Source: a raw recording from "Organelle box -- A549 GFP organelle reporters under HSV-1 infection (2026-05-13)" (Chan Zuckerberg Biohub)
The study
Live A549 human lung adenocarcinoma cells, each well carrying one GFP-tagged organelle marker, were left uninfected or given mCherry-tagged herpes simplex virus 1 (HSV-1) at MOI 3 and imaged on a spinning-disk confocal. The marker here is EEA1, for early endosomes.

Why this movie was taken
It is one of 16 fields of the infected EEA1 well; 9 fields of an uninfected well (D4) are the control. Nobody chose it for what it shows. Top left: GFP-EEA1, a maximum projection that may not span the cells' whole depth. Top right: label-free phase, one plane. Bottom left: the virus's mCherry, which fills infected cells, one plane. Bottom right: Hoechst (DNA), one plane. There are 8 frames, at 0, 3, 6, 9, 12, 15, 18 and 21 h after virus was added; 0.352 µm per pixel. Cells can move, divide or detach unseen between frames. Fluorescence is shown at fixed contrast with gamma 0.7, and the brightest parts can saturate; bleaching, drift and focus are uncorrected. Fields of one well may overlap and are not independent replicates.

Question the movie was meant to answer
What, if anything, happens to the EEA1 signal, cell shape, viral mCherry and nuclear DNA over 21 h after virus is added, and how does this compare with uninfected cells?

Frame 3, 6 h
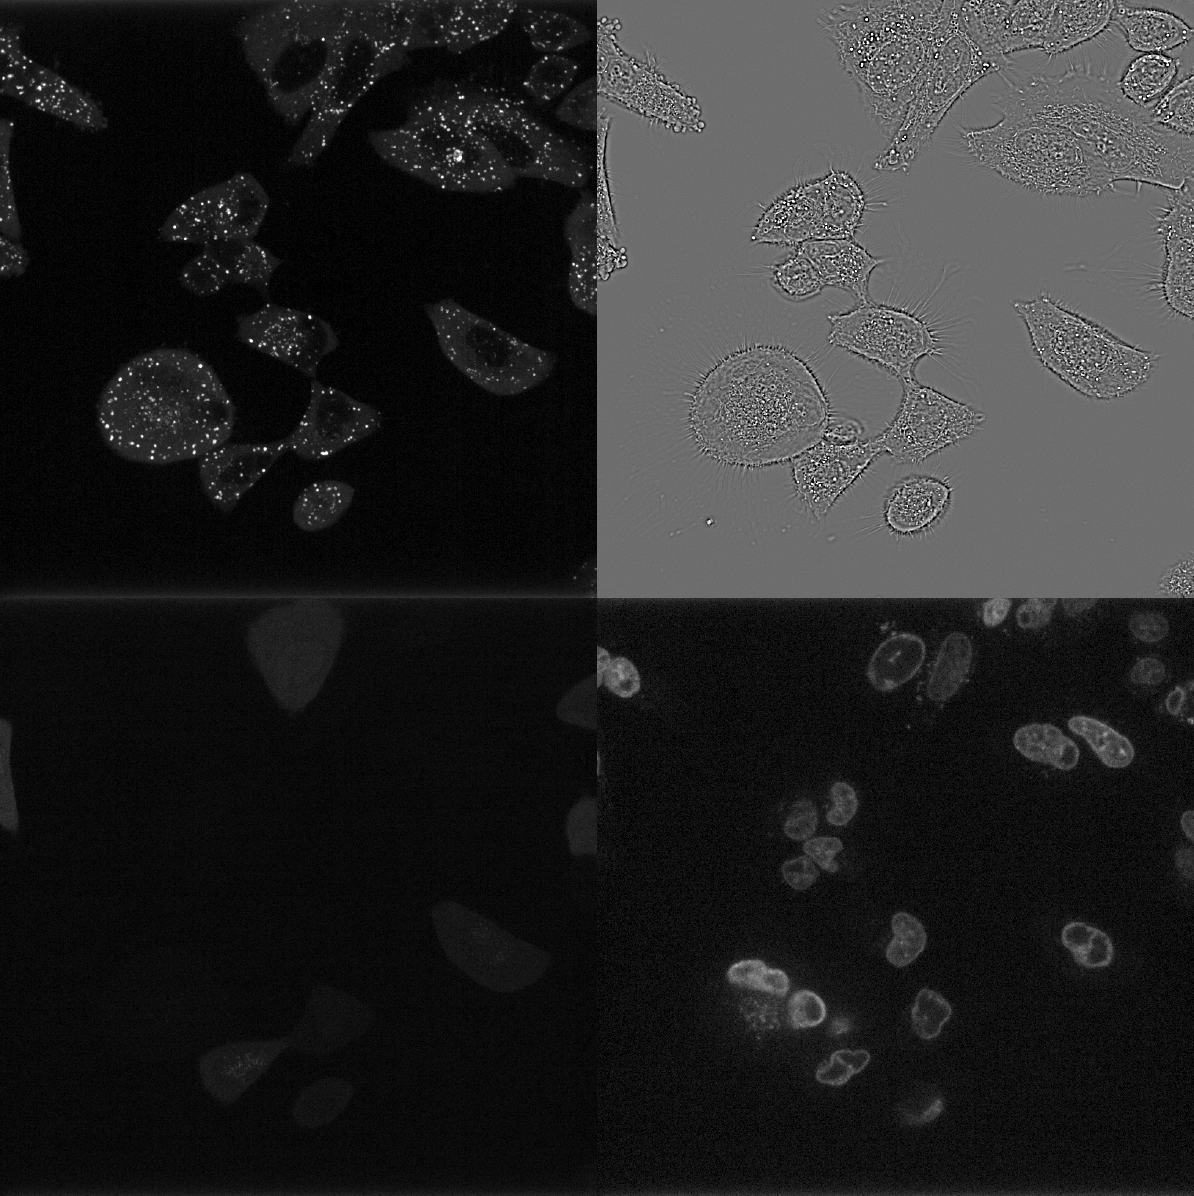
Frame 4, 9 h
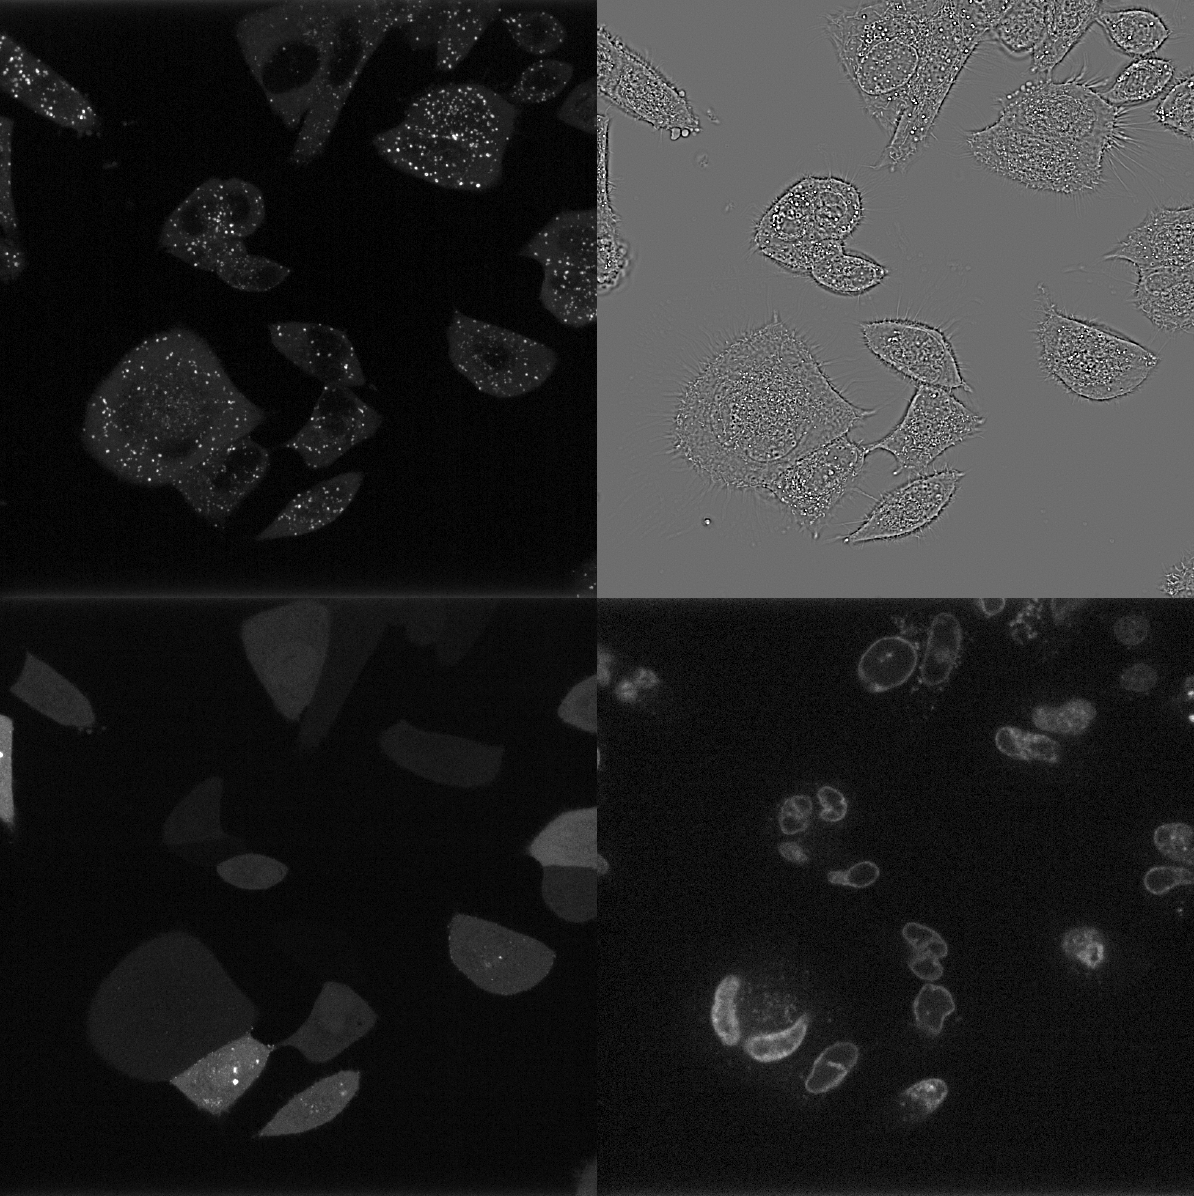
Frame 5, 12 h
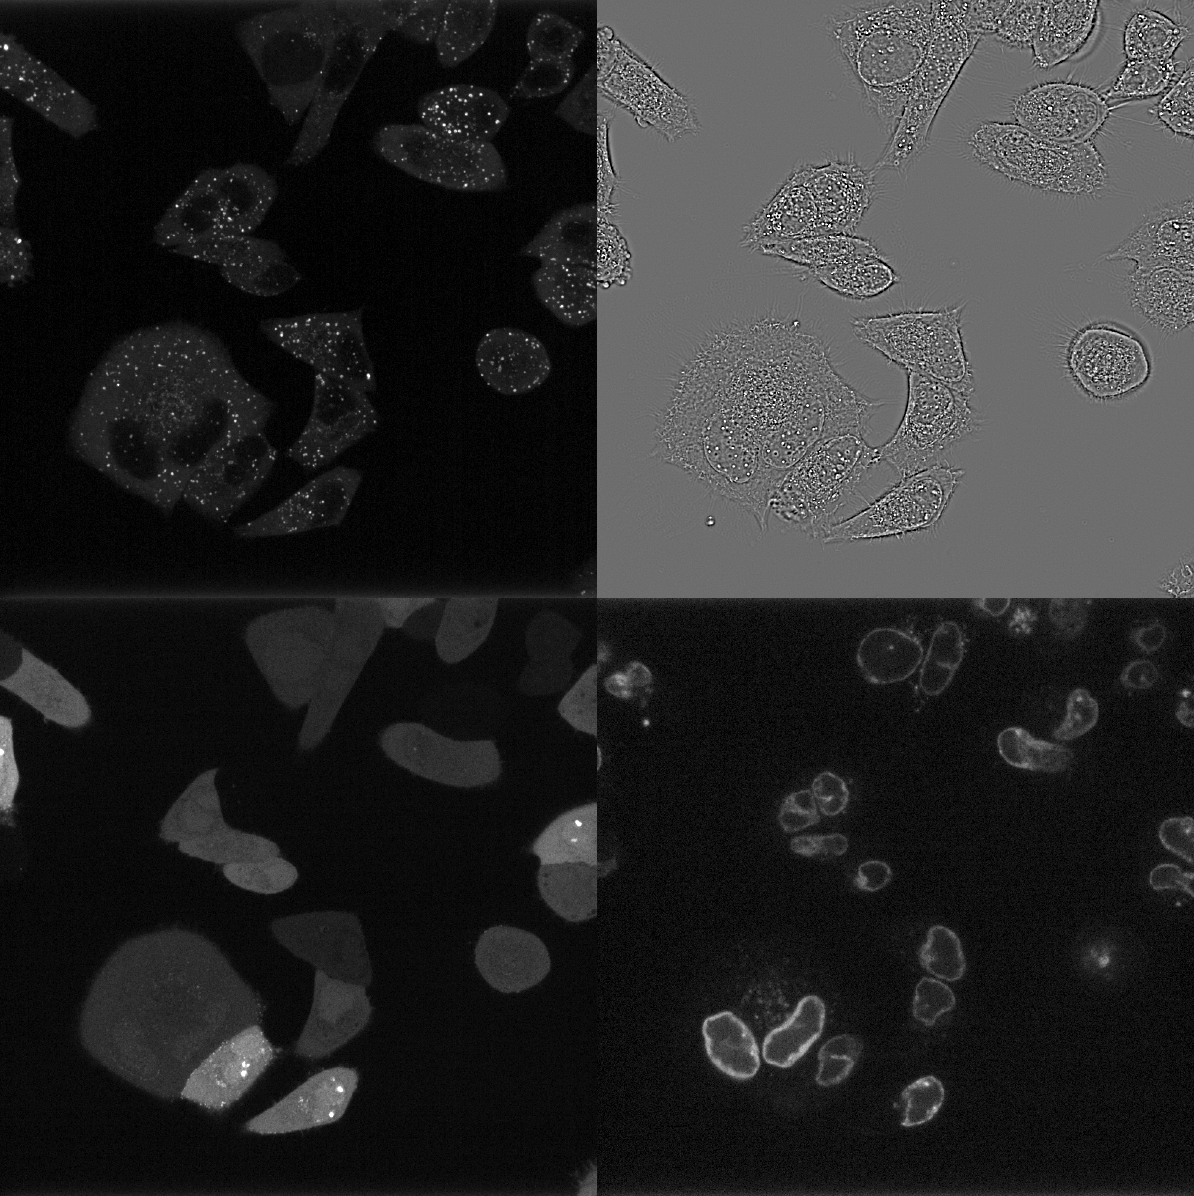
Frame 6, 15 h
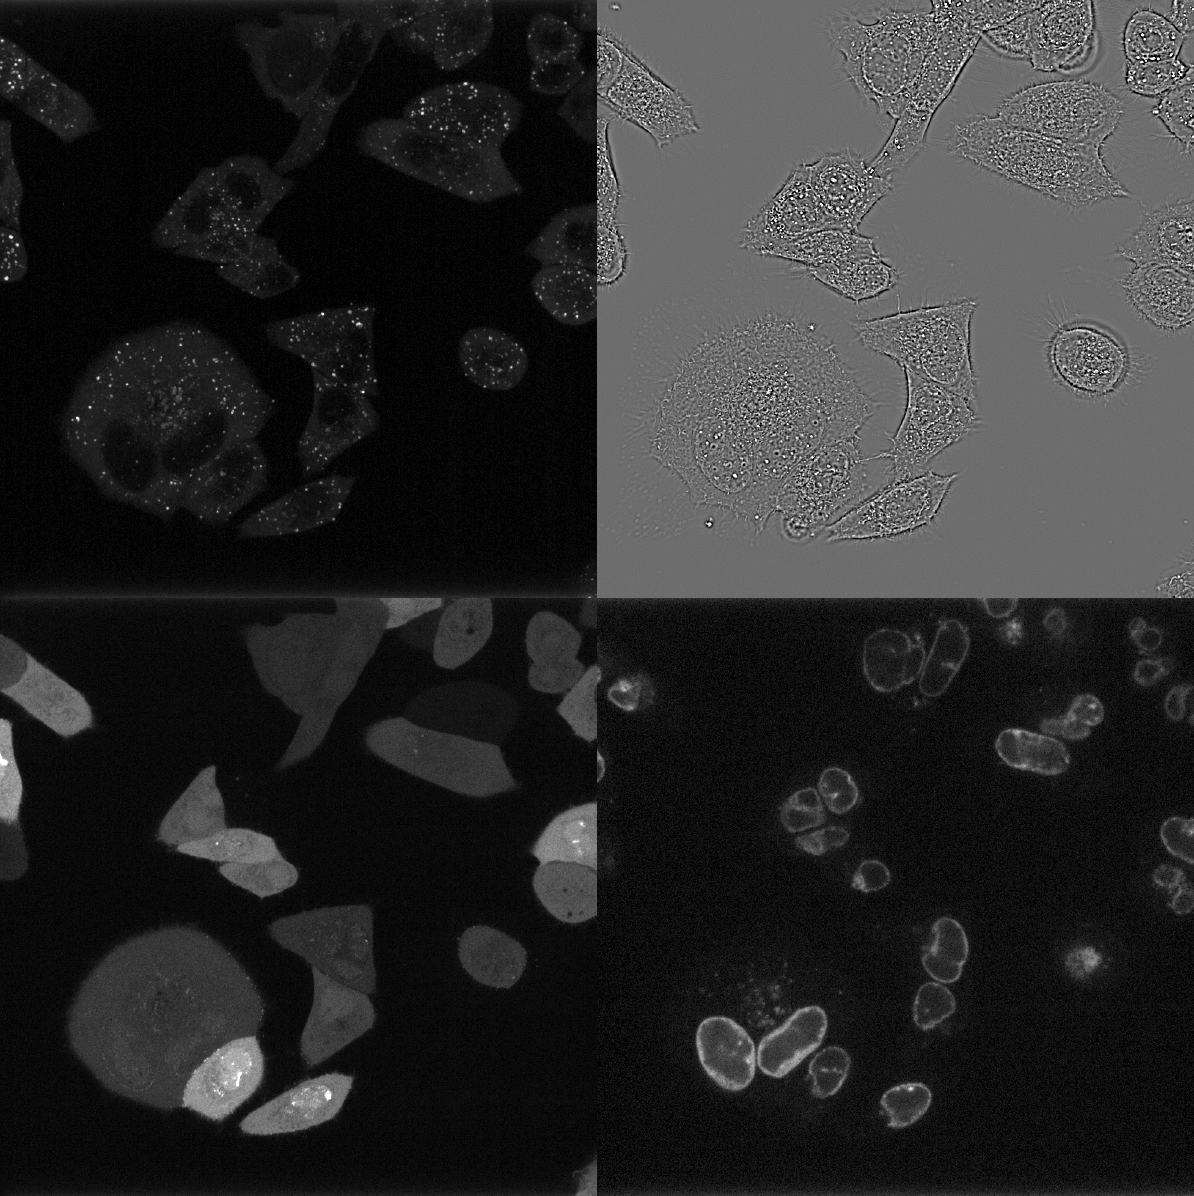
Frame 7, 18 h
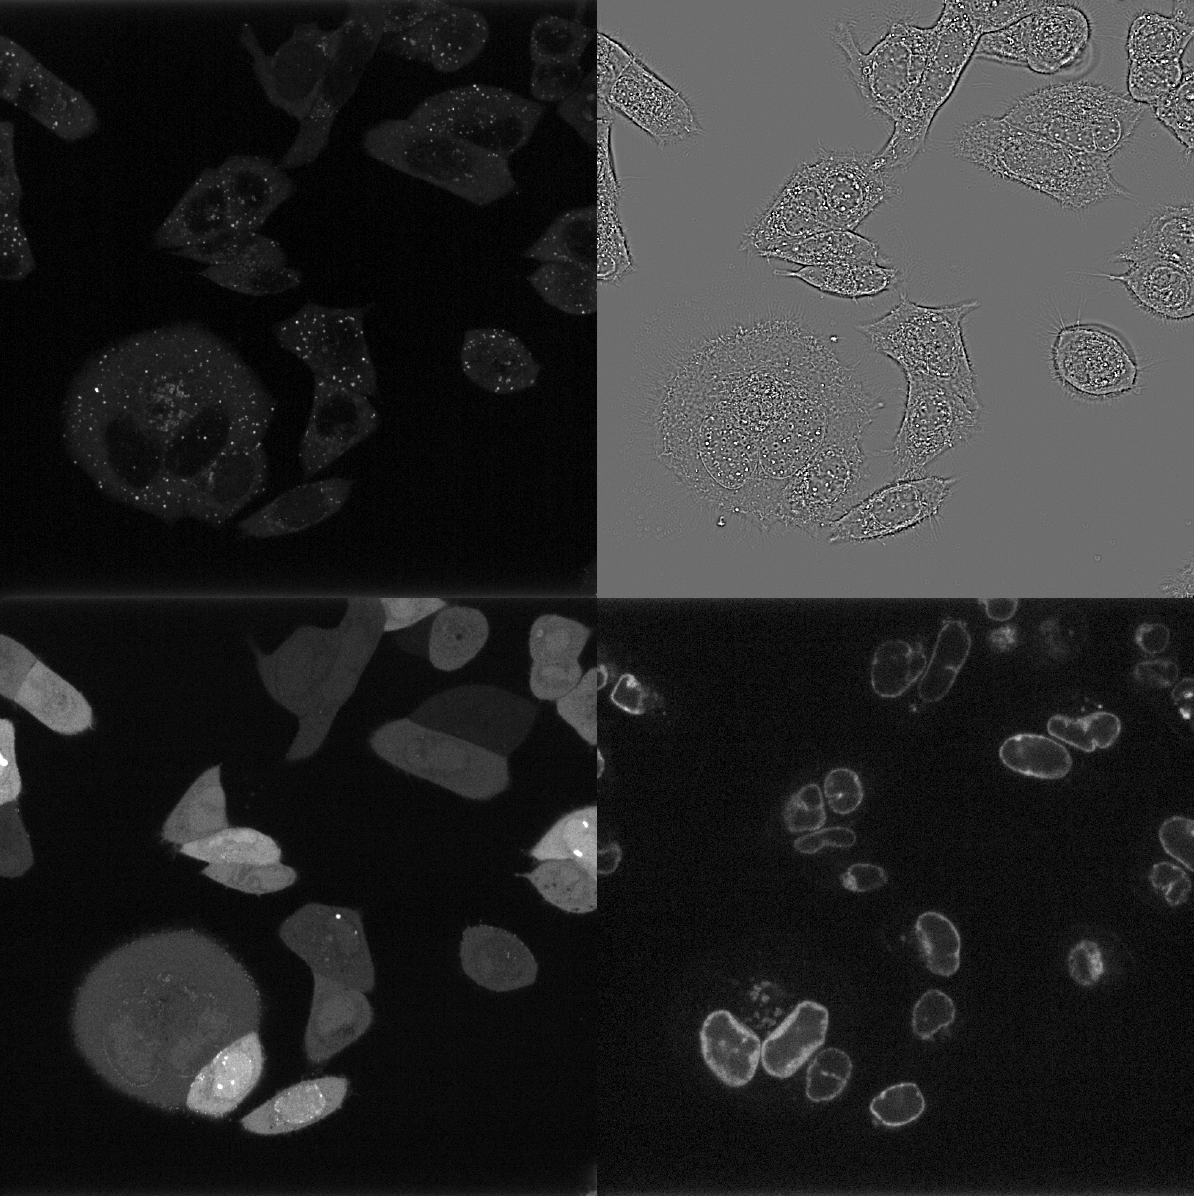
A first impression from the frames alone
Early onset of viral expression does not predict high final expression; some early starters plateau and late starters overtake them. Seen: the upper and isolated right cells are positive by 6 h but change little after about 9-12 h and end dim, while the bright cell beside the giant cell, also early, climbs high. Cells with no or barely detectable mCherry at 9 h (middle central-island cell, divided pair) rise steeply and end brighter than both plateaued cells. Established: single-cell HSV-1 expression varies widely in timing and level. Inference: onset and amplitude may be set separately, for example by entry time versus number of active genomes, host shutoff or an innate or abortive block. The upper cell's nucleus empties early, so its low plateau is not simply a delay.

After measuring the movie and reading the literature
Some early-infected cells stall; later ones overtake
Two of 19 cells that lit up early with a herpes virus's red reporter stopped brightening within hours and were overtaken by most later cells, but across four fields the earlier cells still tended to end brighter.

First, what could not be tested: total mCherry per cell (one plane, unknown thickness), the other 12 infected fields, the cause of any stall, and whether touching cells A and A2 share cytoplasm.

The reader's description of the named cells holds. With gamma removed, the upper cell (A) goes 46, 68, 72, 73, 61, 74 from 6 to 21 h, and the isolated right cell (B) 20, 81, 99, 92, 91, 88, while the equally early cell beside the giant cell climbs from 39 to about 500. The middle island cell, 7 units at 9 h, reaches 454, and the upper-right pair, first measured at 12 h, reaches 242-253. Background noise is below 1 unit and these dim and overtaking cells are unsaturated.

The count narrows the claim. Only 2 of 19 early cells plateau by my criterion, both in this field. Of 39 later cells 34 end brighter than those two, but only 7 end brighter than the median early cell. Over 57 cells in four fields earlier onset goes with a higher final level (rho -0.46, 95% interval -0.66 to -0.21), and the later cell of a pair wins in 30% (351 of 1179). In the main field alone rho is -0.20, not significant. Onset is a moderate predictor. Among the early cells the 9 h level predicts the end well (rho 0.85).

The mCherry panel is one plane, not a projection or average. Display scaling and saturation cannot make A and B flat while neighbours rise in the same frames. Single-plane sampling could affect B, which rounds up at 12 h, and 3 h gaps could hide division. A's neighbour A2 flattens too and the pair converge in brightness, so a local optical effect or shared cytoplasm is not excluded for A. Hand-placed regions, hand-chosen cells and one well limit all figures.

The best explanation is ordinary variation in lag and rate; its cause is untested. A's nucleus is hollow by 6-9 h, which argues against a block before nuclear change, but that measure is noisy (0.76 at 12 h), B does not show it, and C and I are hollow yet kept rising. EEA1 spot loss does not track the stall.

The record reports no kinetics and there is no paper. The idea is in print: HSV-1 lag, slope and total vary, with about 10% of cells slowing or stopping, mostly after division (PMC5676043); HSV-1 mCherry tracks genome number (PMC5161387); vaccinia start time does not predict yield (PMC11347022). What is left is a possible stall without visible division, in two cells.

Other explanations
Probabilities are for the stall of A and B, and are judgements. 1) Few active genomes, about 0.3. For: A and B rise slowly compared with D; genome number correlates with mCherry (PMC5161387). Against: predicts a low slope, not a stop. Untested. 2) Early end of reporter synthesis (exhaustion, shutoff, promoter silencing), about 0.3. For: near-zero net gain from 12 h. Against: I, with a hollow nucleus at 9 h, kept rising to 15 h. Promoter unknown; untested. 3) Sharing of cytoplasm between touching cells A and A2 (fusion), about 0.1 for A. For: their levels converge (73 and 63 at 15 h; 61 and 64 at 18 h) and the watershed could not separate them. Against: they differ again at 21 h (74 and 61), and B is isolated yet stalls. No boundary test was run. 4) Innate or abortive block, about 0.1. Against for A: hollow nucleus. B's nucleus leaves the plane. 5) Cell division after onset, the published cause (PMC5676043), about 0.05. Each of A and B appears as one cell with no division seen, but 3 h gaps limit this. 6) Focus, thickness, local illumination, bleaching, about 0.1 for A and 0.2 for B. Against: in the same frames D rises 1.7-fold and G 3.4-fold from 12 to 21 h, data are linearised and unsaturated. For: A and adjacent A2 flatten together; B rounds up at 12 h. 7) Late starters as second-round infections: could explain some overtaking, not the stall; not testable here.

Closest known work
Nearest: PMC5676043 (passages opened): HSV-1 CFP reporter in H1299, every 20 min for 12 h; lag, slope and total highly variable; in about 10% of cells expression slowed or stopped, largely explained by division. Same: separate kinetic parameters and a small stalled subset (here 2 of 19 early cells). Differs: A549, 21 h, 3 h frames, no division seen in A or B; onset against total was not given in the passages I read. Left as new: only a possible stall without division, in 2 cells. PMC5161387 (opened): CMV-driven mCherry HSV-1 in Vero; rank at 4 h mostly kept to 16 h at MOI 100, less distinct at MOI 10; brightness correlates with genomes replicating. Differs: rank by level at 4 h, not by onset; higher MOI. PMC11347022 (opened): vaccinia in HeLa; start time not correlated with maximum or slope, slope and maximum correlated (R 0.63-0.76). Same claim in another virus; our onset correlation is stronger. PMC10901367 (opened): HSV-1 dual reporter; first-reporter onset weakly related to second-reporter onset (R2 0.22-0.23). PMC5671993 (passages opened): mCherry HSV-1 onset varies by >3 h at MOI 5. PMC12153267 (opened): heterogeneous late-protein reporter and progeny threshold. PMC7948757 (opened): single-cell HSV-1 staging with chromatin and early endosome changes. PMC6570482 and PMC10374626: abstracts only.

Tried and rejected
Watershed for all frames: worked for isolated cells, failed for A/A2 from 15 h and K1/K2, so ROI medians were used. Integrated mCherry: rejected, one plane and unknown thickness. Misplaced ROIs in other3 c, d, e, f and other4 a, c, h corrected before statistics. Automated nuclear segmentation merged touching nuclei, replaced by hand-centred profiles, still unreliable for lobed or off-plane nuclei (A at 12 h, C at 9-15 h, B, G). 'EEA1 loss goes with the stall': not supported, falls in A but not B, and falls in the bright D and E too. 'Recently divided' pair: not verified; two separate cells are already there at 6 h. Hand selection omitted many edge or untrackable cells, and 3 h links of some moving cells are judgements.

